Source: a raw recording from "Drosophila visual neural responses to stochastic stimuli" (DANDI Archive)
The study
The authors image neurons of the motion-detection circuit in the optic lobe of living Drosophila by two-photon microscopy during visual stimulation. They manipulate single cell types to ask how the timing of excitatory and inhibitory inputs relates to the speed tuning of the direction-selective T4 (light edges) and T5 (dark edges) cells.

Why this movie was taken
It is one of many recordings, from a female fly labelled T4T5_GC6f_Mi4_TNT: GCaMP6f (brighter when calcium rises) in T4 and T5, and tetanus toxin blocking synaptic output of Mi4, an inhibitory input to T4. Other files include more such flies and driver-only controls. Left panel: fluorescence at fixed contrast. Right panel: dF/F against each pixel's 25th percentile in this clip, -41.4% (black) to +473.6% (white). The clip covers 0 to 59.69 s, the first 780 of 12762 raw frames, averaged in fours (about 0.31 s per frame, assuming 13 Hz). Visual stimuli were used in the session, but their identity and timing in this clip are not stored. Scale and orientation are unknown. Stored frames appear motion-corrected, so black margins and jumps can occur; horizontal stripes or uniform flicker are probably stray stimulus light. No structures are labelled, and the clip was not chosen for its content.

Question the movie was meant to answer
With Mi4 output blocked, where and when does calcium change in T4 and T5 during a session with visual stimuli?

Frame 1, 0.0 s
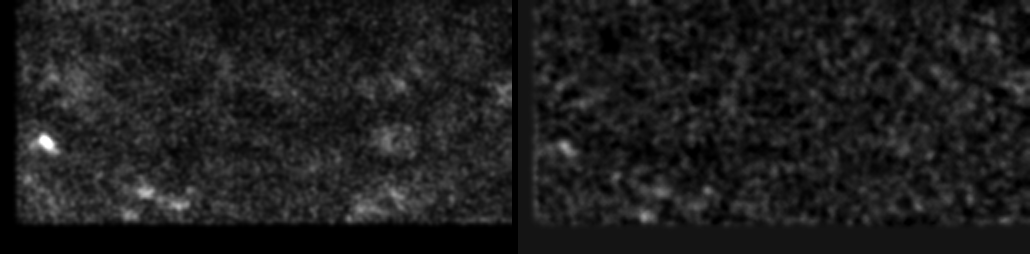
T4 and T5 neurons compute the direction of local motion in the fly's optic lobe. From other work, T4 dendrites in the medulla compare signals from neighbouring columns: Mi1 and Tm3 supply fast excitation, while Mi9, Mi4, C3 and CT1 supply inhibition displaced across the dendrite. GABAergic Mi4 is a slow input on the side that motion in the non-preferred direction reaches first, so it helps suppress that response. T5 draws on Tm cells and CT1 to do a similar job for dark edges. Both send axons to the lobula plate, sorted by direction across four layers.

In this fly, tetanus toxin cleaves synaptobrevin in Mi4, so the cell can still respond but should release little transmitter. T5, not a major Mi4 target, offers a partial comparison, although GCaMP6f here does not separate it from T4.

At the start, most labelled neurites sit at low calcium: GCaMP6f is dim apart from one intense spot and a few weaker clusters. Even that spot is only modestly above its own baseline in dF/F, so much of its brightness is probably standing calcium or dense indicator. The clusters may be axon terminals, but their compartment is unidentified, and one frame cannot reveal a visual response.

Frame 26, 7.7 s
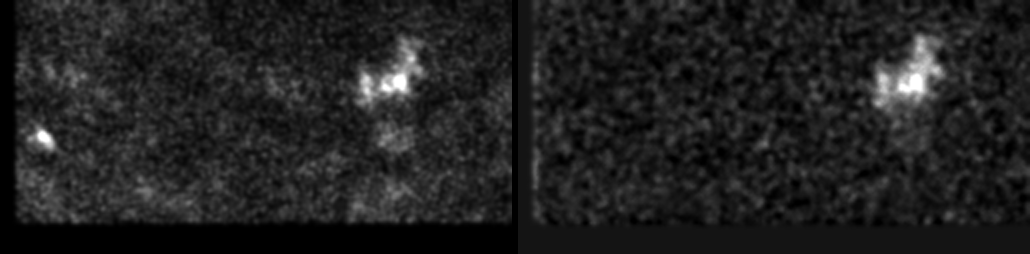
A small group of T4/T5 processes has suddenly become active: after more than 6 s near baseline, a compact, lobed patch starts to rise at 7.1 s, and GCaMP6f reports high calcium by 7.4 s that is sustained at 7.7 s. Depolarization probably opened voltage-gated calcium channels in one branched arbor or several neighbouring terminals. Because most surrounding neurites stay quiet and the standing bright spot barely moves, this looks like local calcium entry rather than tissue shift or stray light. The same patch had risen weakly at 0.3 to 0.6 s and was quiet again by 0.9 s, perhaps the end of an earlier response, although the focus was still settling then.

T4 and T5 map visual space point by point, so a light or dark edge crossing a small part of the visual field could drive such a patch, but without stimulus timing, spontaneous activity remains possible. Nor can one event show what losing Mi4 inhibition contributed.

The bright spot stays bright while its dF/F sinks to background, supporting standing calcium or dense indicator. The weak clusters at the tissue edge fade, perhaps as earlier calcium is cleared or focus drifts slightly.

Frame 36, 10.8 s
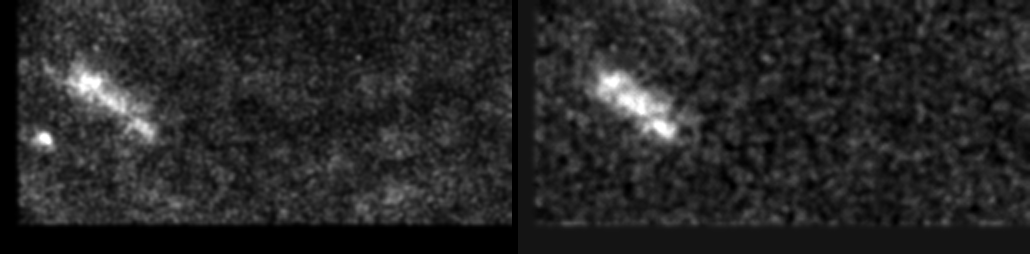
The first group of T4/T5 processes has switched off and a separate group has switched on. Calcium in the lobed patch stays high through 8.3 s, then falls: bright foci remain at 8.6 s, only a faint trace at 9.2 s, and baseline by 9.8 s. The excitatory drive probably ended around 8.3 to 8.6 s, after which pumps and buffers cleared the calcium; GCaMP6f's own off-rate also sets this pace.

After a quiet gap, an elongated band far from the first patch rises strongly between 10.2 and 10.8 s. The tissue between them never lights in sequence, so this is not a wave spreading through the neurites. A second stimulus, elsewhere in the visual field or moving in another direction, could recruit these cells. The band may be a row of terminals within one lobula plate layer, but that is a guess.

Loss of Mi4 output has not left the first group persistently active, though slower decay than in controls cannot be judged here.

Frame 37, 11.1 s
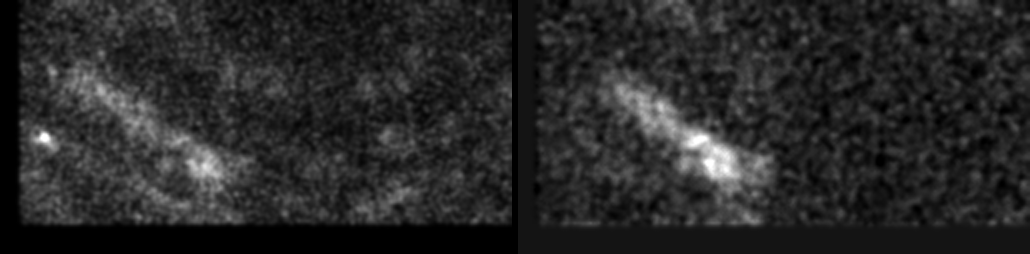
Activity is now travelling along the band of T4/T5 processes: neighbouring stretches take turns rather than switching on together. The end nearer the standing bright spot, strongest at 10.8 s, has dropped to a moderate dF/F, while previously quiet processes beyond the far end now carry the highest calcium. The standing spot stays put, so the tissue has not simply slid.

Because T4 and T5 keep the retinotopic map in their axons, the likeliest cause is an edge crossing the visual field and driving adjacent cells one after another. Passive electrical spread within one neuron would normally take milliseconds, not about 0.3 s. Without a stimulus record, self-generated propagation remains possible.

The dimmer trail behind probably reflects calcium being cleared and GCaMP6f releasing it after drive has passed. Even with Mi4 output blocked, activity stays confined to a narrow strip, but direction selectivity cannot be judged without the opposite motion, and T5 may contribute.

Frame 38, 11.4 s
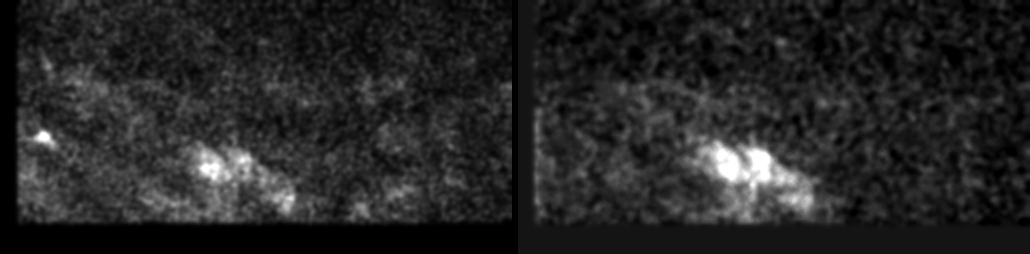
The wave of T4/T5 activity has moved on for a second step in the same direction, which strengthens the case for an edge crossing the retinotopic map. Processes that were only weakly active at 11.1 s, just ahead of the strongest zone, now carry very high calcium, and a fainter rise has begun farther along the strip. The stretch nearer the standing bright spot has meanwhile fallen almost to baseline.

The active zone now resolves into two compact lobes with a dimmer gap between them. These are probably neighbouring terminals or small terminal clusters, perhaps serving adjacent columns. The lobe behind was already active and has brightened further, so each site stays active long enough to overlap with the next.

The trailing stretch dims within about one averaged frame, so calcium entry there probably stopped soon after the drive passed. Blocking Mi4 output has therefore not made these responses long-lasting, although subtler broadening would need the driver-only controls, and T5 may contribute.

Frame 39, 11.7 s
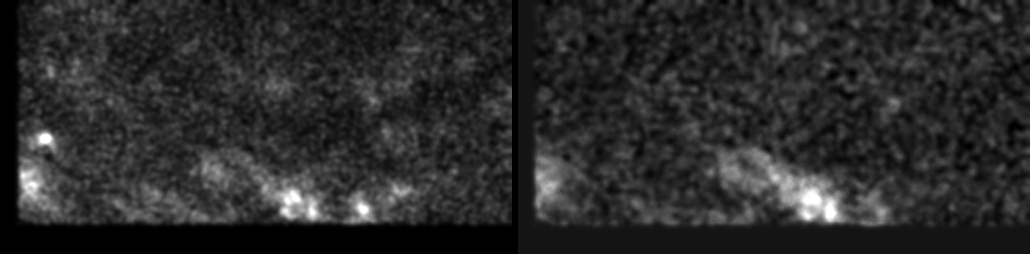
The activity wave in the T4/T5 processes has taken a third step in the same direction. The processes farther along the strip, which had only begun to rise at 11.4 s, now carry the highest calcium in two or three compact foci, probably separate terminals. The two lobes that led the wave have dropped to a moderate dF/F, and a weaker rise now appears beyond the foci. This steady neighbour-to-neighbour handover still fits an edge sweeping the retinotopic map.

The lobes lost most of their signal within about one averaged frame, close to GCaMP6f's own decay. Drive there therefore ended quickly, but a small prolongation caused by losing Mi4 inhibition could be hidden.

A separate group of processes, at the tissue border beside the standing bright spot, has also become moderately active. The standing spot has barely moved, so a large shift is unlikely, although border pixels are less reliable. A second part of the stimulus may be driving these cells, or they may be T4/T5 processes of another subtype.

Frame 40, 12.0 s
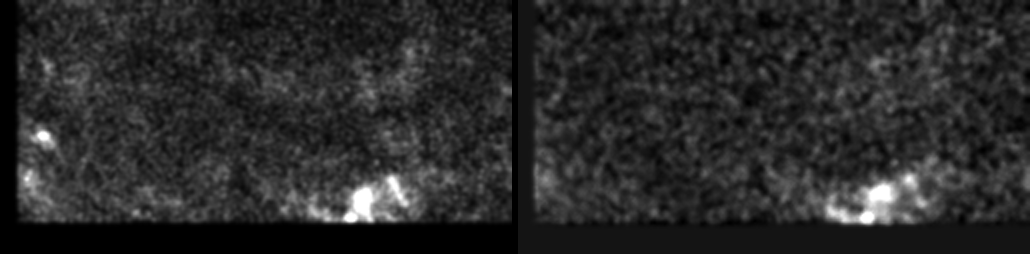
The activity wave in the T4/T5 processes has taken a fourth step in the same direction. Processes that had only a weak rise at 11.7 s now carry very high calcium in two compact foci, probably terminals, and a smaller focus has switched on farther ahead. The foci that led at 11.7 s have lost most of their signal, leaving a moderate remnant along the tissue border.

The active path now bends away from that border. An edge need not trace a straight line through a curved neuropil, so this may be one bowed lobula plate layer, though that is a guess. Some active processes probably lie beyond the imaged border, so the wave's full width is unknown.

The separate group beside the standing bright spot has lost about half of its rise without recruiting visible neighbours. Its drive has therefore probably ended, and the remaining moderate signal fits calcium still being cleared and GCaMP6f releasing it. With Mi4 output blocked these cells start to switch off within about one averaged frame, whether or not they are T4.

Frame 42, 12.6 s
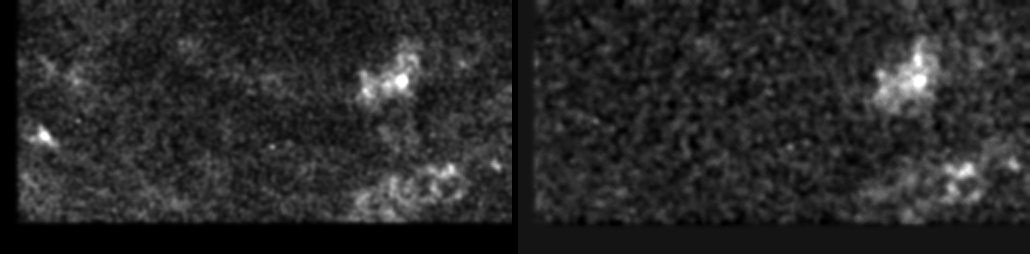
The lobed group of T4/T5 processes that was active at 7.7 s has switched on again, while the original wave keeps advancing and weakens. The group lies well away from the strip; its calcium rises by 12.3 s and peaks around 12.6 s, in nearly the same outline as before. Tissue between it and the strip brightens only weakly, so activity probably did not spread across. Within the group, the strongest activity moves from one side to the other in the same direction as the wave, which suggests the same moving edge. The group could be another lobula plate layer or other T4/T5 compartment whose cells view a similar part of the visual field.

In the strip, calcium first extends into a looped set of processes ahead while the two leading foci remain high. Those foci then fall to a faint remnant, leaving activity in the loop and a small focus farther ahead.

The repeat shows that these processes can be driven twice within 5 s, with full recovery in between. If two layers are responding, reduced direction selectivity without Mi4 output is one possibility, but overlapping stimulus directions or T5 could explain it equally well.

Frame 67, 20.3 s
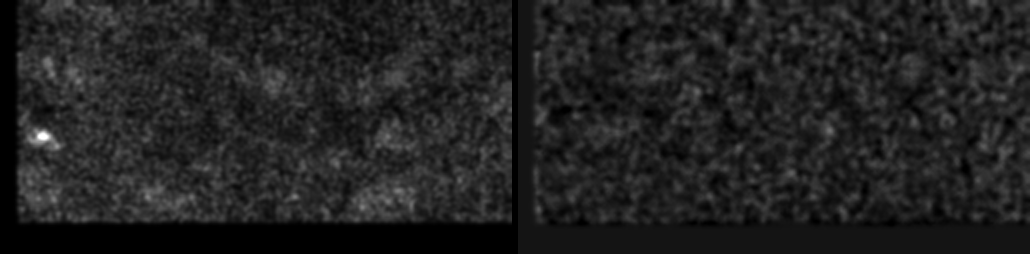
The wave of T4/T5 activity passes on toward the far border, and the circuit then returns to rest. By 12.9 s the lobed group and the looped processes in the strip have lost most of their signal, while processes beyond the lobed group, farther from the standing bright spot, rise to moderate calcium and fade within about half a second. Strip, loop and lobed group are near baseline by 13.8 s. A small signal at the far corner of the tissue then strengthens at 14.2 to 14.8 s and returns weakly around 17.8 s. It could be the next processes along, mostly out of view, although border pixels are less reliable. This onward handover fits an edge leaving the imaged cells' receptive fields better than one stimulus switching off everywhere at once.

Apart from that corner, the processes stay quiet through 20.3 s, with no sustained rebound or repeat wave. Pumps and buffers have cleared the calcium, so losing Mi4 output has not caused ongoing runaway activity here. A steady rise in resting calcium would be hidden by the within-clip baseline, however. The silence also cannot show intact direction selectivity, because motion in the opposite direction may not have been presented.

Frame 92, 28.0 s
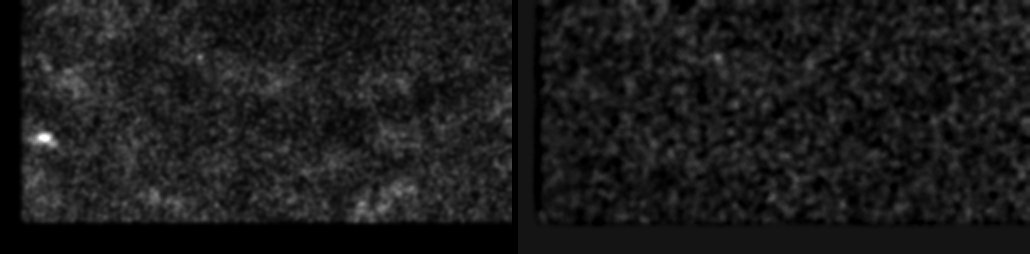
The T4/T5 processes have made one small, brief response in an otherwise quiet interval. At 22.8 s calcium rises weakly in processes near the standing bright spot; by 23.1 s the rise is stronger, locally about threefold over baseline, and has moved along the strip that carried the first wave. At 23.4 s it sits farther along again, and by 23.7 s it is gone. The order is the same as in the first wave, away from the standing spot, but the response is weaker and dies out partway. An edge whose direction, speed or position suits these cells poorly could do this, or one whose best-responding cells lie outside the imaging plane.

Before and after this, the processes stay at rest through 28.0 s. The dim clusters and the standing spot remain in place, so the labelled tissue is still in view. In other work, T4 and T5 respond little to a static or blank scene, so the stimulus may then be absent, stationary or outside these cells' receptive fields; motion in a direction they still reject is also possible. Without Mi4 output, these cells show no obvious spontaneous bursting.

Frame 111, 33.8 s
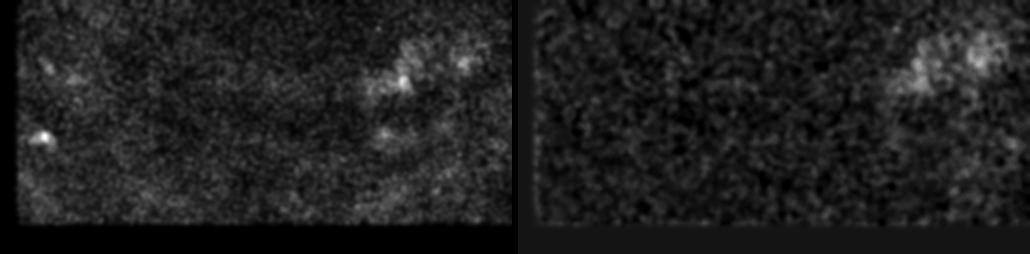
A group of T4/T5 processes has become active again, about 10 s after the small response at 23 s. These processes, on the far side of the tissue from the standing bright spot, sit at baseline through 33.5 s. By 33.8 s, GCaMP6f reports a moderate calcium rise in two neighbouring clusters joined by weaker signal. The nearer cluster is part of the lobed group active at 7.7 and 12.6 s, and the farther one includes the processes that were last to respond at 12.9 s. The standing spot and most other neurites barely change, so local calcium entry explains this better than a focus shift or stray light.

The two clusters are probably groups of terminals serving adjacent parts of the visual field, driven by renewed motion there, although spontaneous activity remains possible. Their joint activity could mean a wider stimulus, or an edge that crossed both faster than the indicator decays. This one active frame cannot give a direction, or show whether calcium is still climbing.

The abrupt onset in cells that responded before supports reading the preceding rest as missing or ineffective drive. Without stimulus timing or controls, it does not reveal what blocking Mi4 output changed.

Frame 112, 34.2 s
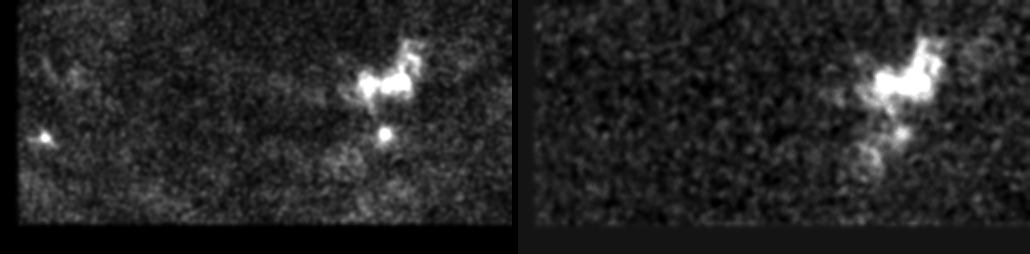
The T4/T5 response has intensified and concentrated in the lobed group, while the cluster beyond it is switching off. The lobed group, nearer the standing bright spot, climbs from moderate calcium to the top of the dF/F scale and spreads into adjoining branched processes on that side. The farther cluster drops to a weak remnant within one averaged frame. This handover makes an edge crossing neighbouring receptive fields more likely than one wide stimulus driving both clusters together.

A compact focus nearby, probably a terminal with more resting calcium or indicator, also brightens, but its dF/F rise is smaller. A still weaker rise begins beyond it.

Activity is now shifting toward the standing spot, opposite to the first wave, in which the lobed group fired before the farther cluster. That probably means reversed motion. The lobed group has now taken part in activity running both ways, as its outline at 7.7 and 12.6 s lies almost wholly inside the present one. Terminals of oppositely tuned subtypes, or of T4 and T5, may lie too close together here to separate. Weakened selectivity without Mi4 would look similar, so the overlap alone cannot show it.

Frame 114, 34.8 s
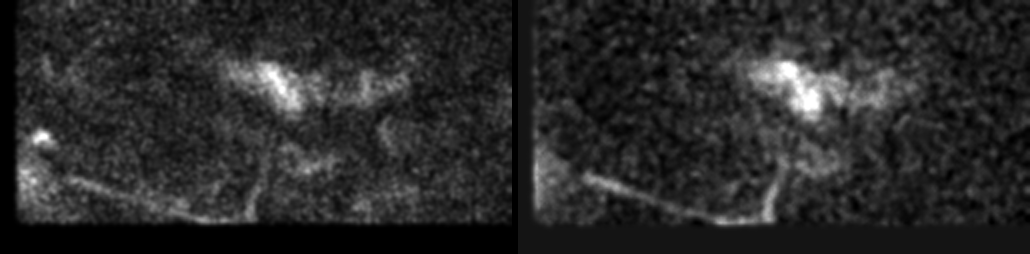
The T4/T5 wave continues toward the standing bright spot, while the tissue also seems to shift through the focal plane. The lobed group that led at 34.2 s weakens as activity spreads into neighbouring processes by 34.5 s. By 34.8 s those neighbours carry the highest calcium and the old leader only a weak to moderate trace. This handover still fits an edge crossing the retinotopic map. A separate, V-shaped group nearer the border switches on strongly by 34.5 s and keeps about half of its peak at 34.8 s, perhaps another lobula plate layer or T4/T5 subtype driven by the same stimulus. The group at the tissue border beside the standing spot, active at 11.7 s, also rises again to moderate calcium by 34.8 s.

Long, thin processes, probably neurites, appear all at once by 34.8 s, while the compact focus gives way to a faint outline and resting clusters on the far side lose their usual pattern. Brief brain movement, perhaps from the fly's own behaviour, explains this better than calcium entry into those processes. Some of the fading and shape change in the active groups may therefore be focus loss, so decay here cannot be used to judge the effect of losing Mi4 output.

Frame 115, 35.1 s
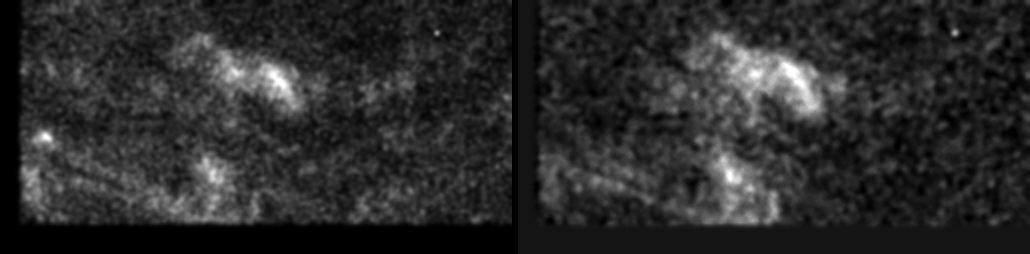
The T4/T5 wave takes another step toward the standing bright spot. A moderate calcium rise now extends from the leading group into previously quiet processes ahead, while the far trailing branch drops to near baseline. The leading group itself stays close to its peak, with its strongest signal along a curved band, so the wave is broadening forward before its rear has emptied. Recruitment in front with loss behind keeps an edge crossing the retinotopic map the likeliest cause.

A second, compact group has also become strongly active near the tissue border, well separated from the wave by weaker tissue. It lies in the strip that carried the first wave at 11.1 to 11.4 s, so the same part of the map is probably being driven again, on this occasion after the V-shaped group farther along. The two rows of processes are thus both being recruited toward the standing spot, as if one edge were crossing two lobula plate layers or compartments in parallel.

The long, thin neurites have faded and blurred and the far-side clusters have partly regained their resting look, so the brain is moving back toward its earlier focal plane. Active rows alone do not show weakened direction selectivity without Mi4 output.

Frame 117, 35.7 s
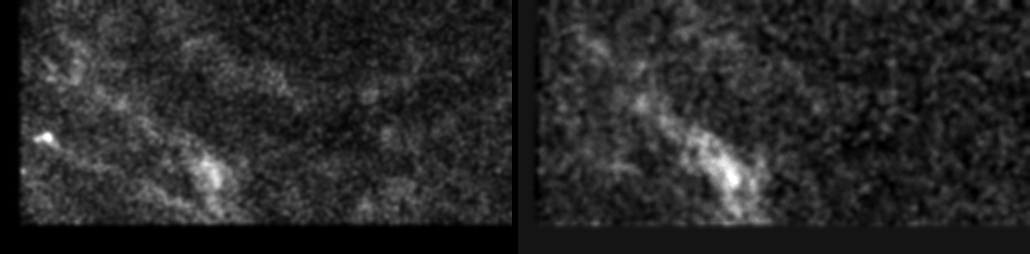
The upper row of the T4/T5 wave fades, and activity now runs backward along the strip that carried the first wave. The old leading group falls to a moderate remnant by 35.4 s as processes just ahead of it stay moderately active, and the row holds only weak signal by 35.7 s, as expected if drive stopped and calcium was being cleared. The group in the strip near the tissue border climbs to the top of the dF/F scale by 35.4 s without moving relative to the standing bright spot. Tissue elsewhere has regained its resting appearance, so this is calcium entry rather than labelled processes coming into view.

By 35.7 s this group's core has dimmed slightly, while a tapering band of moderate calcium reaches toward the side of the tissue where the standing spot lies. The band follows the stretch active at 10.8 s, but calcium now rises first near the border and only later toward the standing spot. The order is thus the reverse of the first wave, so an edge moving the other way across the same part of the visual field is the likeliest cause. The responding cells could be oppositely tuned subtypes lying side by side, so the reversal does not show lost selectivity.

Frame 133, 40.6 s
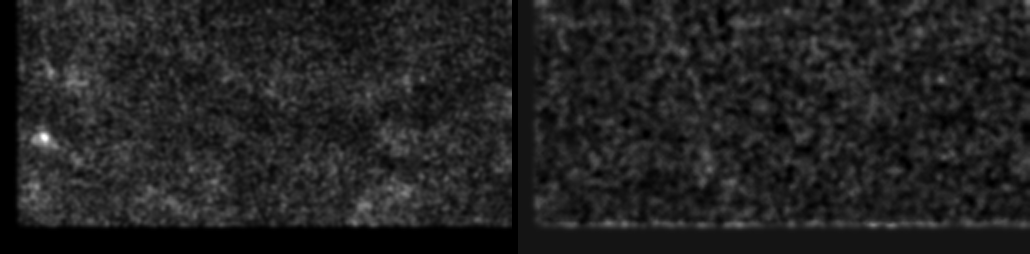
The T4/T5 group in the strip switches off, and the imaged circuit returns to rest, but this shutdown has a longer tail than earlier ones. Between 35.7 and 36.6 s the group loses more than half of its signal, and the band reaching toward the standing bright spot disappears by about 36.3 s, so the main drive probably ended in that interval. The group's core then declines slowly: a weak remnant is clear at 37.2 s and only a faint trace is left by about 40 s. The lobed patch, by contrast, had fallen to a small fraction of its peak about 1.2 s after its drive ended. Lingering calcium or weak continuing input could each produce the tail. Prolonged excitation without Mi4 inhibition is also possible, but one event without controls cannot show that.

No new processes light up beyond the vanished band. That does not argue against an edge, because the band's far end is where the first wave entered the imaged strip, so a reversed wave would leave the imaged cells there. The resting clusters keep their usual appearance through the decay, so focus drift probably contributes little to the tail.

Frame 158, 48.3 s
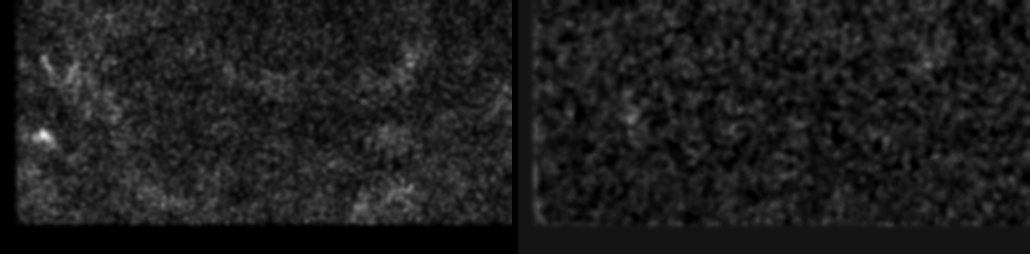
The T4/T5 processes stay largely at rest for nearly another 8 s, with no strong or travelling calcium rise, and then a weak response appears at its end. A faint elongated patch in the strip is still just detectable to about 43 s and is lost in noise by 44.3 s, the last of the slow tail. This again fits absent, static or off-target motion, and loss of Mi4 output still produces no obvious spontaneous bursting.

From 47.7 s two separate sites rise together. A small cluster within the stretch that was active at 10.8 s peaks at 48.0 s and is weaker at 48.3 s, while the lobed processes on the far side stay slightly raised throughout. The standing bright spot and resting clusters keep their usual appearance, so a focal shift is the less likely cause, although the thin branched neurites near the spot look somewhat sharper. Both sites belong to processes that responded strongly before, so this is probably weak calcium entry under a stimulus that suits them poorly, by direction or by position. The rise is too small and brief to show any order between the two sites.

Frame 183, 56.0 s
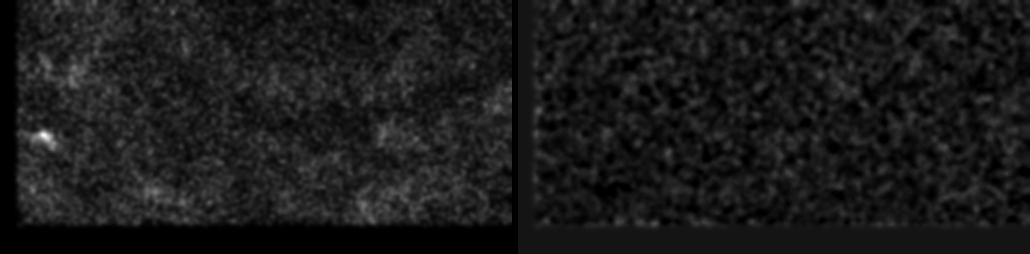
The T4/T5 processes return to rest after the weak rise at 48 s and stay there, about 19 s after the last strong response faded. The small cluster is back in the noise by 48.6 s, and the far-side processes keep a slight rise until about 49.5 s and have lost it by 50.8 s. A response this weak and short did not recruit neighbours, as expected if drive only just reached these cells. The thin neurites near the standing bright spot blur over the same period and briefly sharpen again at 54.8 s without any matching dF/F rise. Small changes in their sharpness therefore do not by themselves produce a calcium-like signal at the two sites.

The standing spot persists, so the labelled tissue is still in view and effective visual drive is probably missing. Without Mi4 output, T4/T5 activity in this clip still comes as local episodes separated by rests, some strong and some barely above noise, but whether their size or selectivity has changed needs stimulus timing and controls.

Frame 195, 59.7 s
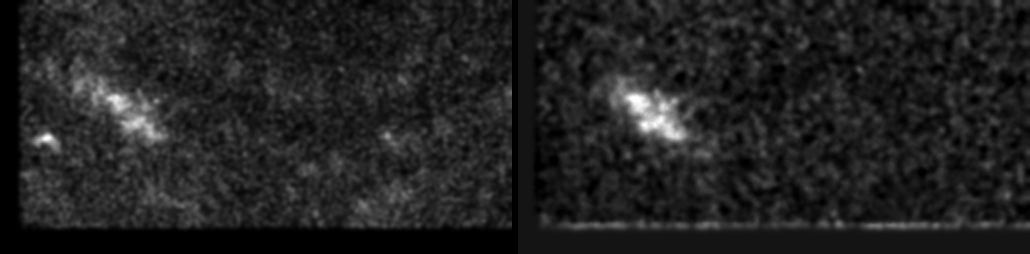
The strip of T4/T5 processes near the standing bright spot has switched on again, about 11 s after the weak rise at 48 s. These processes are at baseline through 59.1 s; calcium is already near the top of the dF/F scale at 59.4 s and remains so at 59.7 s in several compact foci, probably terminals. The standing spot stays in place and the rest of the tissue stays quiet, so this is local calcium entry rather than a focus shift.

The active stretch almost exactly repeats the one at 10.8 s, and between the two frames its centre edges away from the standing spot, as the first wave did. The same cells are probably being driven by the same stimulus, about 49 s later. In between, activity began again at about 22.8, 33.8 and 47.7 s, so episodes come every 11 to 14 s, with the small ones at 23 and 48 s between the large ones. A repeating schedule of stimuli, perhaps differing in direction, explains this better than spontaneous bursting. The lobed patch's response at 7.1 to 9.2 s did not recur at the matching time, however, so the repetition is not complete.

The clip ends here, so the full path, decay and any effect of losing Mi4 output remain open.

